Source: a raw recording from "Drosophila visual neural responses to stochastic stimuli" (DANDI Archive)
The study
The authors image neurons of the motion-detection circuit in the optic lobe of living fruit flies during visual stimulation, and alter ion channel expression in single cell types to ask how the timing of excitatory and inhibitory inputs sets the speed tuning of motion detection.

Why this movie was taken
It is one of many recordings collected to measure the response dynamics of individual cell types. This is a control female with no manipulation listed (Mi1_GC6f); other flies had the potassium channel slowpoke reduced or overexpressed in Mi1. Mi1 neurons, excitatory medulla inputs to the T4 motion detectors, carry GCaMP6f, which brightens as calcium rises. One two-photon fluorescence panel (930 nm excitation), grey scale. The clip is an excerpt, 0 to 59.69 s, 195 frames, each averaging 4 raw frames (about 0.31 s), so faster changes are blurred. Times assume the stated 13 Hz rate; a series header says 3 Hz, taken to be an error. Stored frames appear already motion-corrected, which can leave black margins and jumps; 1 px smoothing, fixed contrast, enlarged 2x, no bleaching correction. Scale is not recorded; the view may be rotated or mirrored. Visual stimuli were used in the session, but those shown during this clip are not stored. Horizontal stripes or uniform flicker are probably stray stimulus light.

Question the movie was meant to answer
Does the calcium signal of Mi1 neurons change over time in a control fly during a visual-stimulus session, and if so where and how quickly?

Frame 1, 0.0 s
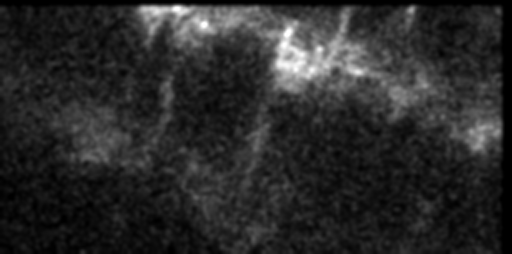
Mi1 neurons repeat once per column of the fly's medulla, so each one samples roughly one point of visual space. From other work, an Mi1 neurite crosses the medulla and arborizes mainly in layers M1, M5 and M9-10. Its main input is L1, which releases less glutamate when light increases. This helps lift inhibition of Mi1: the glutamate-gated chloride channel GluClα is needed for ON responses when lost brain-wide but not when lost from Mi1 alone, and GABA receptors contribute, so several synapses share the sign inversion (PMC6845231). Mi1 then depolarizes, calcium enters, and its terminals release acetylcholine onto T4 dendrites in M10. T4 compares this excitation with differently timed inputs from other cells, so Mi1's kinetics help set which speeds T4 prefers. In this unmanipulated fly, slowpoke, the calcium-activated potassium channel that can help repolarize Mi1, should be at its normal level, and GCaMP6f reports the resulting calcium.

The arbors of several neighbouring columns form an oblique, clumpy band, strongest in a cluster near its middle, while thin neurites run from the band toward a fainter, more diffuse zone, probably another arbor layer; which layers these are cannot be settled here. Arbors outshine neurites partly because they pack in more labelled membrane and cytoplasm. One frame cannot separate resting calcium, indicator level and focus from activity, so the bright cluster is not yet evidence of a response; later changes within the same arbors are the test.

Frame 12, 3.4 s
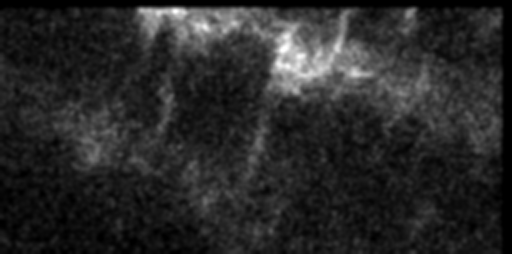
The Mi1 arbor at the far end of the band, just inside the field edge, loses most of its extra GCaMP6f signal within about 0.6 s and stays dim through 3.4 s. The bright mid-band cluster and the thin neurites hold roughly steady, so bleaching or a general drop in excitation is unlikely. The change is confined to about one column, as expected if neighbouring Mi1 cells sample different points in space.

The arbor was probably caught at the end of a calcium transient. As an Mi1 cell repolarizes, its voltage-gated calcium channels close, and pumps and buffers clear the calcium. GCaMP6f typically decays over a few tenths of a second, which fits this drop. Slowpoke may help the repolarization, but nothing here isolates its part.

A small focus shift could also dim an arbor at the edge, and the less bright arbor next to it does flicker and become more diffuse. A return of the signal in the same place would favour calcium.

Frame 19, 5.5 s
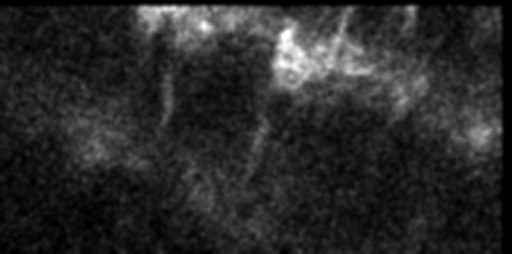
The Mi1 arbor at the far end of the band appears to start a second calcium transient. It stays dim, with only weak flicker, through 5.2 s, then its GCaMP6f signal jumps within one averaged frame to a compact, column-sized patch at 5.5 s, in the same place as before. This return strengthens the calcium reading of the earlier drop. The mid-band cluster, the neurites and the neighbouring arbor change no more than their usual flicker, so neither a general rise in excitation nor a large focus shift fits; a small local one at the edge remains possible.

A rise within about 0.3 s fits calcium entering through voltage-gated channels as the cell depolarizes, since GCaMP6f typically rises faster than it decays; the averaging hides the true onset. Probably light increased at this column's point in space, lifting L1's inhibition, but without the stimulus record spontaneous activity cannot be excluded. Since only one frame shows the rise, the next must confirm that it lasts.

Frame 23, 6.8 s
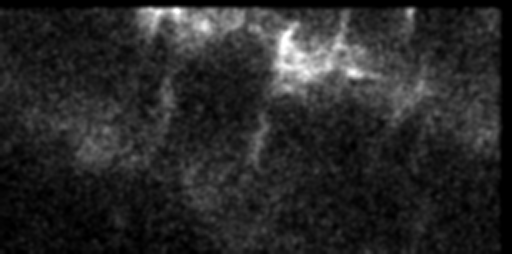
The far-end Mi1 arbor finishes what looks like a second brief calcium transient. Its GCaMP6f signal stays high through 5.8 s, so the rise was not a one-frame fluctuation, then weakens at 6.2 s and is faint and diffuse by 6.5 to 6.8 s. This fall over a few tenths of a second resembles the first one, as expected if the cell repolarizes, its calcium channels close and calcium is cleared. The indicator's own decay probably sets much of that time, so the underlying voltage change could be shorter. A short response would suit Mi1's role of giving T4 timed excitation, but two events without a stimulus record cannot show what drives it.

The mid-band cluster stays bright overall, with no sustained rise or fall. Its fine branches, the neurites and the neighbouring arbor change in sharpness and visible length from frame to frame, which suggests the tissue is moving slightly through the focal plane. Focus therefore remains a stronger alternative for the edge arbor than my last note allowed.

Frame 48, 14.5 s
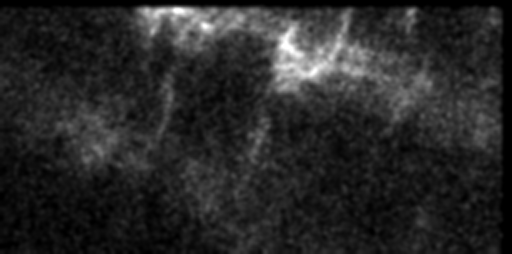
The far-end Mi1 arbor appears to go through two more calcium transients, and the gap beside it has one of its own. The gap's GCaMP6f signal jumps by more than half within one averaged frame at 7.4 s, stays high at 7.7 s and is back near its earlier level by 8.6 s, while the far-end arbor brightens only slightly. An adjacent Mi1 cell probably depolarized without its neighbour. The far-end arbor then begins to rise at 8.9 s and peaks as a column-sized patch at 9.2 s, and jumps from baseline again at 11.7 s. Both rises decay with a time constant of about 0.6 to 0.8 s and are gone within about 1.5 s, so calcium is cleared between events rather than building up.

The rises at 5.5, 9.2 and 11.7 s are 3.7 and 2.5 s apart, which is recurrent but not strictly regular. A recurring light increase at this column's point in space, spontaneous activity or movement could each produce it, and the stimulus record is missing.

The neighbouring arbor is slightly stronger at 9.2 s but not at 11.7 s, when the tissue also shows no detectable shift, which favours a column-specific calcium signal. The mid-band cluster stays bright while its branches sharpen and blur, so its steady glow mainly reflects indicator level or resting calcium.

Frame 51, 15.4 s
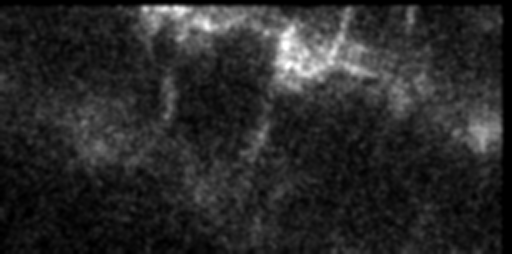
The far-end Mi1 arbor starts what looks like its fifth calcium transient. Its GCaMP6f signal is weak and diffuse from 14.5 to 15.1 s, then rises within one averaged frame to a compact, column-sized patch at 15.4 s, as abruptly as at 5.5 s. A steep rise from a settled baseline fits voltage-gated calcium entry on a fresh depolarization, with the averaging hiding the true onset.

The timing helps separate calcium from focus. A fine branch beside the mid-band cluster sharpens and the neighbouring arbor gathers into two clumps by 15.1 s, probably as the tissue shifts slightly, yet the far-end arbor is still dim. When it does jump, those structures look much the same, which weakens a shared focus change, though not a local one at the edge.

This onset comes 3.7 s after the one at 11.7 s, against 2.5 and 3.7 s between the earlier ones. That suits a recurring but not strictly timed drive, and spontaneous or movement-linked activity remains possible.

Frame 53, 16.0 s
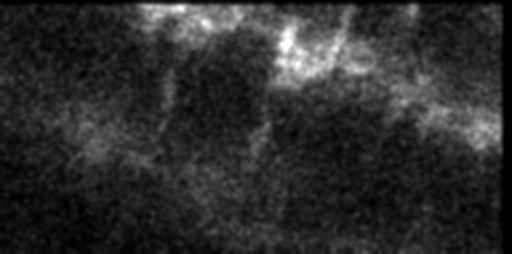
The far-end Mi1 arbor keeps its calcium raised and even gains a little: its GCaMP6f signal climbs through 15.7 s to a peak at 16.0 s, so the jump at 15.4 s was not a one-frame fluctuation. At 16.0 s the gap between this arbor and its neighbour brightens by more than half in one averaged frame, making that end of the band nearly continuous.

An adjacent Mi1 cell is probably depolarizing about half a second after the first, as it might if light increased at a neighbouring point in space. The same place brightened abruptly at 7.4 s while the far-end arbor changed little, so this site can be active on its own.

The tissue does shift in this frame, however. The fine branch beside the mid-band cluster gives way to a small ring-like profile, the neighbouring arbor becomes broader and somewhat brighter, and a thin process sharpens near the diffuse zone. A focus change may therefore enlarge the gap signal; a gradual fall while the tissue stays displaced would favour calcium.

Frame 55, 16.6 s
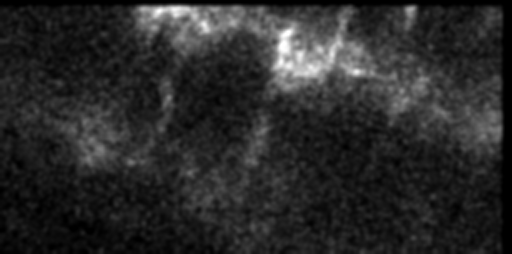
The far-end Mi1 arbor comes down from its fifth apparent calcium transient. Its GCaMP6f signal drops by almost half of its rise at 16.3 s and is weak and diffuse by 16.6 s, about 1.2 s after onset, though not yet fully at baseline. This fall resembles the earlier ones, with a time constant near 0.6 s, and fits repolarization closing calcium channels while pumps and buffers clear the calcium, with indicator decay probably stretching the time course.

The gap beside it declines in the same way rather than vanishing: it keeps more than half of its rise at 16.3 s and less than a third at 16.6 s. The tissue is still displaced at 16.3 s and returns only by 16.6 s, so the first part of the gap's fall occurs without a matching shift back. A smooth decay at that pace favours a calcium transient in an adjacent Mi1 cell, peaking at or just after the far-end arbor's own maximum. The shift may have exaggerated the size of both signals at 16.0 s, but it does not set their time course. The mid-band cluster shows no matching fall.

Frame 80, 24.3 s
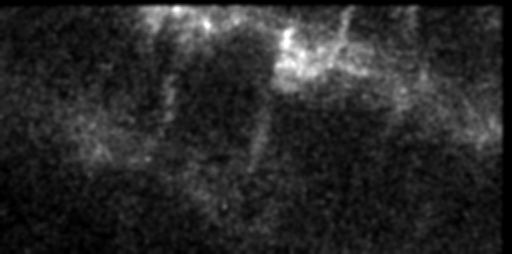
The far-end Mi1 arbor clears its remaining calcium and then appears to go through three more transients. Its GCaMP6f signal reaches baseline by about 17.5 s and stays there through 19.7 s. It rises modestly at 20.0 to 20.3 s, jumps more strongly at 22.5 s, and, before that signal has gone, climbs again at 23.4 s to a peak at 23.7 s that nearly matches the largest so far. By 24.3 s it is falling. The rises at 15.4, 20.0, 22.5 and 23.4 s are 4.6, 2.5 and 0.9 s apart, so the activity is irregular; a varying stimulus and spontaneous activity would both fit.

The gap beside it joins only the last event, rising at 23.4 s, peaking at 23.7 s and falling with a similar course. Two adjacent Mi1 cells probably depolarize nearly together here, whereas at 22.5 s only the far-end one does. The tissue shows no detectable shift in the plane across 23.4 to 24.0 s and the neighbouring arbor barely changes, so a focus change is a weak explanation for this pair.

The mid-band cluster keeps its strong signal while its branches sharpen and blur, showing no sustained calcium change. That persistence also argues against substantial bleaching.

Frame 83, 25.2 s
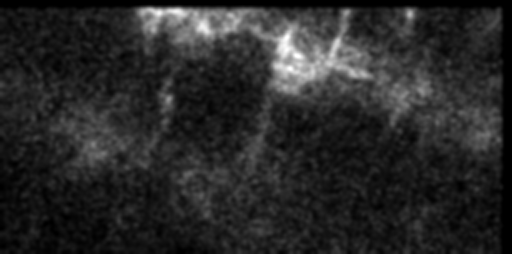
The far-end Mi1 arbor returns toward its calcium baseline, finishing the strong transient that peaked at 23.7 s. Its GCaMP6f signal is still modestly raised at 24.6 s, becomes faint and diffuse by 24.9 s, and is only a weak patch at 25.2 s. From the peak, this decline follows the same course as earlier ones, with a time constant of about 0.6 s, as expected when calcium entry has stopped and clearance and indicator decay set the pace. The gap beside it has already come most of the way down.

The neighbouring arbor does not dim with it, so a general drop in excitation is unlikely. The tissue is moving: the fine branch leaving the mid-band cluster sharpens and lengthens by 24.9 s, then looks shorter and thicker at 25.2 s, when a small shift of the field occurs. Real branch growth is very unlikely this fast. Because most of the fall precedes that shift, movement explains little of it. The cluster's overall signal holds, giving no sign of a calcium response there.

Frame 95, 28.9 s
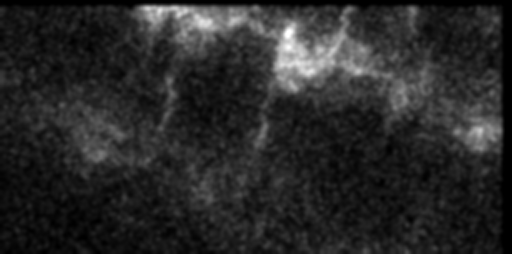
The far-end Mi1 arbor appears to begin another strong calcium transient, its first since the one that peaked at 23.7 s. Its GCaMP6f signal stays faint and diffuse from 25.8 to 28.6 s, then rises by over two thirds within one averaged frame to a compact, column-sized patch at 28.9 s, with finer processes beside it. A fast rise from a quiet baseline again fits depolarization opening voltage-gated calcium channels.

The neighbouring arbor offers a partial focus check. It changes shape throughout, and shows a small rounded profile at both 27.1 and 28.9 s, yet the far-end arbor is dim at the first of these and bright at the second. The tissue also shows no detectable shift in the plane as the signal jumps. That favours calcium, though a small local change in depth remains possible.

The mid-band cluster, the neurites and the gap do not brighten clearly with it, so the signal is specific to about one column, unlike the paired rise at 23.7 s. About 5 s of quiet after several closely spaced events further argues against a strict rhythm. Whether this rise lasts is not yet known.

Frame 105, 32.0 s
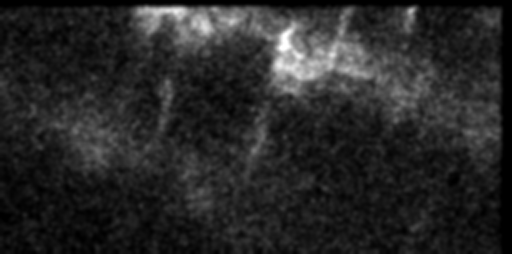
The far-end Mi1 arbor appears to complete one calcium transient and pass through another. Its GCaMP6f signal has largely fallen by 29.5 s and is faint by 29.8 to 30.5 s, so the rise at 28.9 s was brief. The signal then returns as a column-sized patch at 31.1 s, weakens at 31.4 s and is diffuse by 32.0 s. Both falls fit repolarization followed by calcium clearance, blurred by the indicator's own decay. The bright phases are only about 2.2 s apart, which suits an irregular or varying drive better than a fixed rhythm.

Focus still complicates this. The neighbouring arbor sharpens into a forked branch at 31.4 s and blurs at 32.0 s, so tissue movement may contribute to the last fall. At 29.5 s, however, its processes are well defined while the far-end arbor has already dimmed, so the two do not simply focus together. The mid-band cluster shows no matching rise or fall, keeping the apparent response local.

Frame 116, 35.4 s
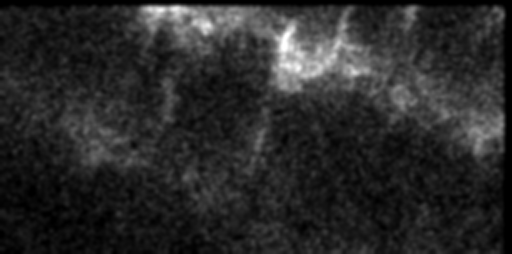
The gap beside the far-end Mi1 arbor has a calcium transient of its own, and then the far-end arbor starts another. The gap's GCaMP6f signal jumps at 32.3 s, peaks at 32.6 s and is nearly back by 33.2 s, while the far-end arbor stays close to baseline. As at 7.4 s, an adjacent Mi1 cell probably depolarized alone, which shows that the two sites can act independently.

The far-end arbor remains faint and diffuse through 34.8 s, then rises within one averaged frame to a column-sized patch at 35.1 s and keeps that level at 35.4 s, when the gap begins to rise too. This fits depolarization admitting calcium, 4 s after the previous onset, with the adjacent cell following about 0.3 s later.

Focus is a limited rival. The tissue shifts slightly as the signal jumps at 35.1 s, so a contribution cannot be excluded. The rounded profile in the neighbouring arbor returns only at 35.4 s, however, a frame after the far-end arbor has brightened, so that branch position does not cause the rise. The mid-band cluster shows no sustained change.

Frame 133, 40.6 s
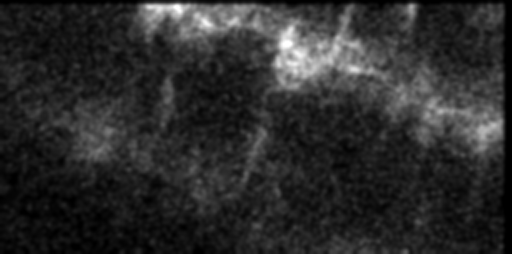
The far-end Mi1 arbor passes through a burst of calcium transients that ends with a larger, shared rise. Its GCaMP6f signal peaks at 35.7 s together with the gap beside it. The gap is back at baseline by 36.9 s, while the far-end arbor falls only to a slightly raised level before jumping alone at 37.5 s and again, more strongly, at 39.4 s. Each of those falls within about a second, and the gap shows only a small separate rise at 38.8 s. The shorter spacing, about 2 s, and the incomplete falls suggest that depolarizations now come fast enough for calcium not to be fully cleared.

The last rise is different. The far-end arbor climbs at 40.3 and 40.6 s, and at 40.6 s the gap's signal almost doubles in one averaged frame, joined to the arbor by a bright process. The far side of the arbor and the neighbouring arbor also gain signal. Several adjacent Mi1 cells, or more of their arbors, may be depolarizing together.

The tissue shifts from 40.3 to 40.6 s, so a focus change could contribute to this shared rise. It did not accompany the jumps at 37.5 and 39.4 s, which are better evidence for calcium. The mid-band cluster stays bright without a matching rise.

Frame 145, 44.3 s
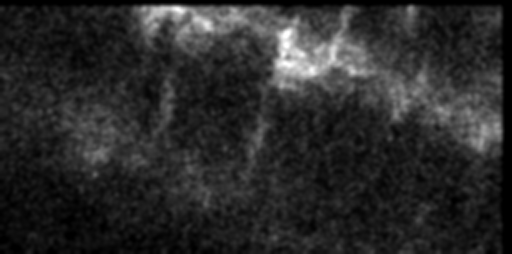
The far end of the Mi1 band enters a sustained high-calcium state instead of the brief transients seen earlier. The far-end arbor's GCaMP6f signal stays high from 40.6 to 44.3 s, with peaks near 41.8 and 43.7 s and a dip at 43.1 s that remains well above its earlier baseline. Indicator decay alone, with a time constant near 0.6 s in the earlier events, is too fast to hold a signal this long, so calcium would have to keep entering, through prolonged depolarization or transients that follow before the last is cleared.

The gap beside it shares this state. Its signal remains nearly twice its resting level through 41.8 s, eases by 43.4 s and rises again with the far-end arbor at 43.7 s, although its bright process breaks up into changing patches. The outer part of the far-end arbor stays raised as well. Adjacent Mi1 cells are therefore probably active together, more broadly than in any earlier event.

Focus remains a rival, since the state began as the tissue shifted and the neighbouring arbor keeps showing different branches. Yet the tissue returns to its usual in-plane position from 41.5 to 42.2 s and the far-end signal is at its highest then. A change in depth is not excluded. The mid-band cluster shows no matching sustained rise.

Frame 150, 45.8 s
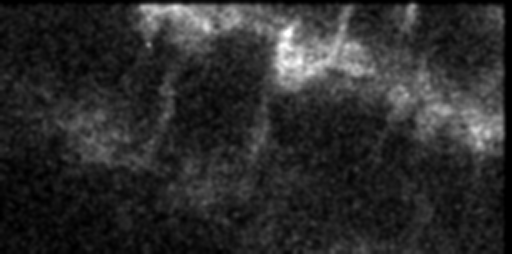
The far-end Mi1 arbor lets its calcium subside only partly and then rises again. Its GCaMP6f signal weakens through 44.6 s and is more diffuse at 44.9 s, but it stays clearly above the baseline it held before 35 s, so clearance does not catch up. It recovers from 45.2 s and is compact and bright at 45.5 and 45.8 s, the highest level so far. The gap beside it follows the same course, easing to 44.9 s without reaching its resting level, returning as small clumps at 45.5 s and broadening into a patch at 45.8 s. Two adjacent Mi1 cells may be depolarizing nearly together on top of the sustained state, perhaps because light increased at neighbouring points in space.

Focus is a serious rival for part of this. The tissue shifts at 45.5 s, and the neurite entering the mid-band cluster sharpens into a continuous curve. The far-end signal has already begun to recover at 45.2 s, however, before that shift, and the neighbouring arbor's rounded profile appears only at 45.8 s, after the arbor is bright. The cluster itself shows no matching rise.

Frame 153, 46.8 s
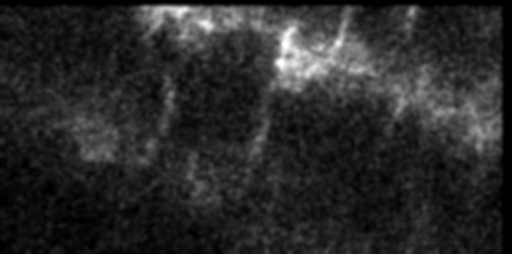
The far-end Mi1 arbor comes down from its latest apparent calcium peak, about 1.3 s after it became bright. Its GCaMP6f signal eases at 46.2 s, keeps weakening through 46.5 s and is diffuse by 46.8 s, though still far above the baseline held before 35 s. This fall is more gradual than several earlier ones. Calcium entry is probably tapering off rather than stopping, so that clearance only slowly gains on it. The gap beside it falls from a broad patch to small, changing clumps but also stays well above its resting level, so both sites relax only partly and the sustained state continues.

Focus can explain only part of this. The neighbouring arbor loses its rounded profile by 46.2 s, while the far-end arbor is still fairly bright, so the brightness does not depend on that tissue position alone. Yet by 46.8 s the neighbouring arbor shows a slanting process and a small patch sharpens near the diffuse zone, so movement probably contributes to the late dimming. The mid-band cluster stays bright, arguing against a general drop in excitation.

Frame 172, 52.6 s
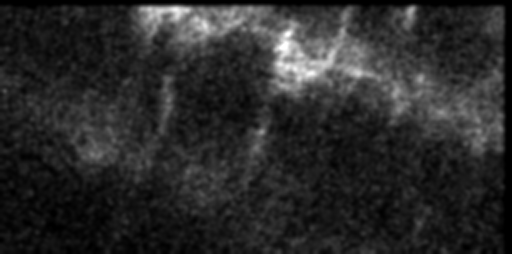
The far end of the Mi1 band settles to a raised plateau rather than to its old calcium baseline. The far-end arbor's GCaMP6f signal declines to a diffuse level by about 48 s and stays there, with small fluctuations, to 51.1 s; even at its lowest, near 50.5 s, it is about a third above the level it held between events before 35 s. A column-sized patch builds at 51.4 s, peaks at 51.7 s and mostly fades by 52.6 s, as expected from a short depolarization followed by clearance, about 6 s after the previous onset.

The gap beside it keeps its own course. Its signal stays high throughout and peaks at 48.3 and again at 49.8 s, as a small bright clump, while the far-end arbor is low and diffuse; it hardly joins the rise at 51.7 s. The two sites therefore appear to be driven separately, with an adjacent Mi1 cell now the more active one.

The raised plateau persists while the tissue moves through several positions, including the one most common earlier, so an in-plane shift does not account for it; a lasting change in depth could. The mid-band cluster shows no matching change.

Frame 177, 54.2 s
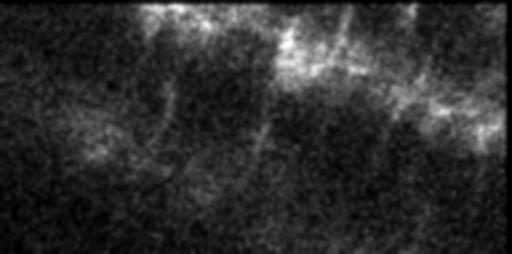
The far-end Mi1 arbor appears to start another strong calcium transient, this time together with the gap beside it. Its GCaMP6f signal stays diffuse through 53.8 s, somewhat above the baseline held before 35 s, then jumps within one averaged frame to a compact, column-sized patch at 54.2 s. The gap, already raised, brightens by about 40% in the same frame to its highest level of the clip so far. The neighbouring arbor gains a little as well. Two or more adjacent Mi1 cells may be depolarizing within about 0.3 s of each other, as if light increased across neighbouring points in space; the averaging hides any order between them.

The neighbouring arbor reshapes throughout, with a fine process in view at 52.9 and 53.8 s while the far-end arbor is dim, so movement alone need not brighten it. That process fades as the jump occurs and the tissue shifts slightly sideways, however, so focus may contribute. The mid-band cluster and neurites show no matching rise, which argues against a general increase in excitation. Whether both signals last is not yet known.

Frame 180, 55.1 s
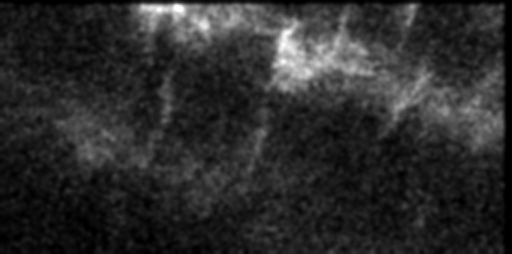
The far-end Mi1 arbor and the gap beside it clear most of the calcium from their shared transient. The arbor's GCaMP6f signal loses almost half of its rise by 54.5 s and is diffuse by 54.8 to 55.1 s, near the level from which it started. The gap's patch shrinks to a small spot at 54.5 s and then to clumps, but its overall signal stays high, close to where it was before the jump. A brief depolarization of adjacent Mi1 cells fits, with calcium clearance and the indicator's decay setting a fall about as fast as those of the earlier transients. Most of those also peaked in a single averaged frame, so the short peak here is not unusual.

A momentary focus shift could still have added to the peak. The neighbouring arbor shows a sharp slanting process at 55.1 s, as it did during the dimming at 46.8 s, which suggests a recurring tissue position. Most of the fall precedes that sharpening, so this position cannot account for all of it. The mid-band cluster stays bright, arguing against a general drop in excitation.

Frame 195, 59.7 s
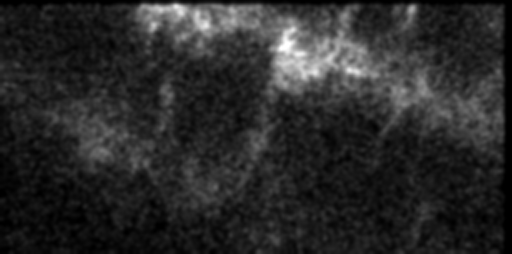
The far-end Mi1 arbor shows one more calcium transient and then drifts back toward its original baseline. Its GCaMP6f signal jumps at 55.7 s, is still a compact patch at 56.0 s and has mostly fallen by 56.6 s, as expected from a brief depolarization followed by clearance. The gap beside it does not jump at 55.7 s, and rises only slightly at 56.6 s with the neighbouring arbor. Over the last 3 s the far-end arbor declines almost to its early baseline, while the gap eases but remains clearly raised, so the state that began near 40.6 s is fading at different speeds in the two places.

Across the clip, calcium probably changes in this control fly at the far end of the band: in the outermost arbor and, less often, in the gap beside it. Transients typically rise within about 0.3 s, decay with a time constant near 0.6 s and recur irregularly, first singly and later on a sustained elevation. The mid-band cluster's steady signal argues against substantial bleaching and shows no clear response. Without the stimulus record, visual drive and spontaneous activity cannot be separated, local movement cannot be fully excluded, and slowpoke's contribution remains untested.

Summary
Mi1 neurons repeat once per medulla column. From other work, light increments reduce glutamate release from L1, which with GABAergic circuits lifts inhibition (PMC6845231). Mi1 then depolarizes, calcium enters and it excites T4, so its time course helps set which speeds T4 prefers.

Two adjacent sites at the far end of the band probably had recurrent calcium transients. The outermost arbor's GCaMP6f signal was falling at 0.0 s and rose at 5.5, 9.2, 11.7, 15.4, 20.0, 22.5, 23.4, 28.9, 31.1, 35.1, 37.5 and 39.4 s. The gap beside it rose alone at 7.4 and 32.3 s, and with or just after the arbor at 16.0, 23.4 and 35.4 s. From 40.6 s both entered a raised state with peaks on top, including 45.8 and 54.2 s; by 59.7 s the arbor was almost back to baseline but the gap was not. Abrupt rises and decays with a time constant near 0.6 s fit calcium entry followed by clearance, filtered by the indicator. The mid-band cluster stayed bright without a clear response.

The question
Largely answered for where and how fast, not for why. Calcium probably changes at the far end of the band, in about two columns. The arbor is bright at 15.4, 28.9 and 45.8 s and diffuse at 14.5 and 59.7 s, while the mid-band cluster varies by only about 2% (standard deviation). Isolated rises mostly took one averaged frame, about 0.3 s, and faded within about 1.5 s; averaging and indicator kinetics prevent faster estimates, and all times depend on the 13 Hz rate. The jumps at 11.7, 28.9 and 39.4 s, which come without a detectable shift of the tissue, are the best evidence. Focus remains a partial rival where the tissue did shift, as at 16.0 and 40.6 s. Visual drive cannot be shown without the stimulus record.

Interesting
First, only the far end of the band fluctuates. In three other control recordings of this dataset, Mi1 arbors at several places along the medulla vary by tens of percent, in one of them together on a roughly 10 s cycle. Here most cells may have viewed an unchanging part of the scene, or responded poorly, and the isolated transients may be spontaneous. The contrast is fairly certain, its cause is not. Mapping receptive fields and measuring ΔF/F per column would test this.

Second, activity changed from separate transients to a raised state at 40.6 s that lasted well over 10 s. It persisted when the tissue returned to its earlier in-plane position, which favours calcium, but a lasting change in depth is possible. Drive may have been prolonged, or transients may have merged. Confidence is moderate. Full-rate data with controlled flash durations would separate these; comparing slowpoke-reduced flies could then test whether that channel limits duration.

Third, the two sites are partly independent: the gap fired alone at 7.4 and 32.3 s, the arbor alone at 11.7, 28.9 and 39.4 s, and both at 16.0, 23.7, 35.7 and 54.2 s. Adjacent Mi1 cells may sometimes share input. Confidence is moderate. Volumetric imaging with a calcium-insensitive red marker, with stimuli covering one or two columns, would decide.

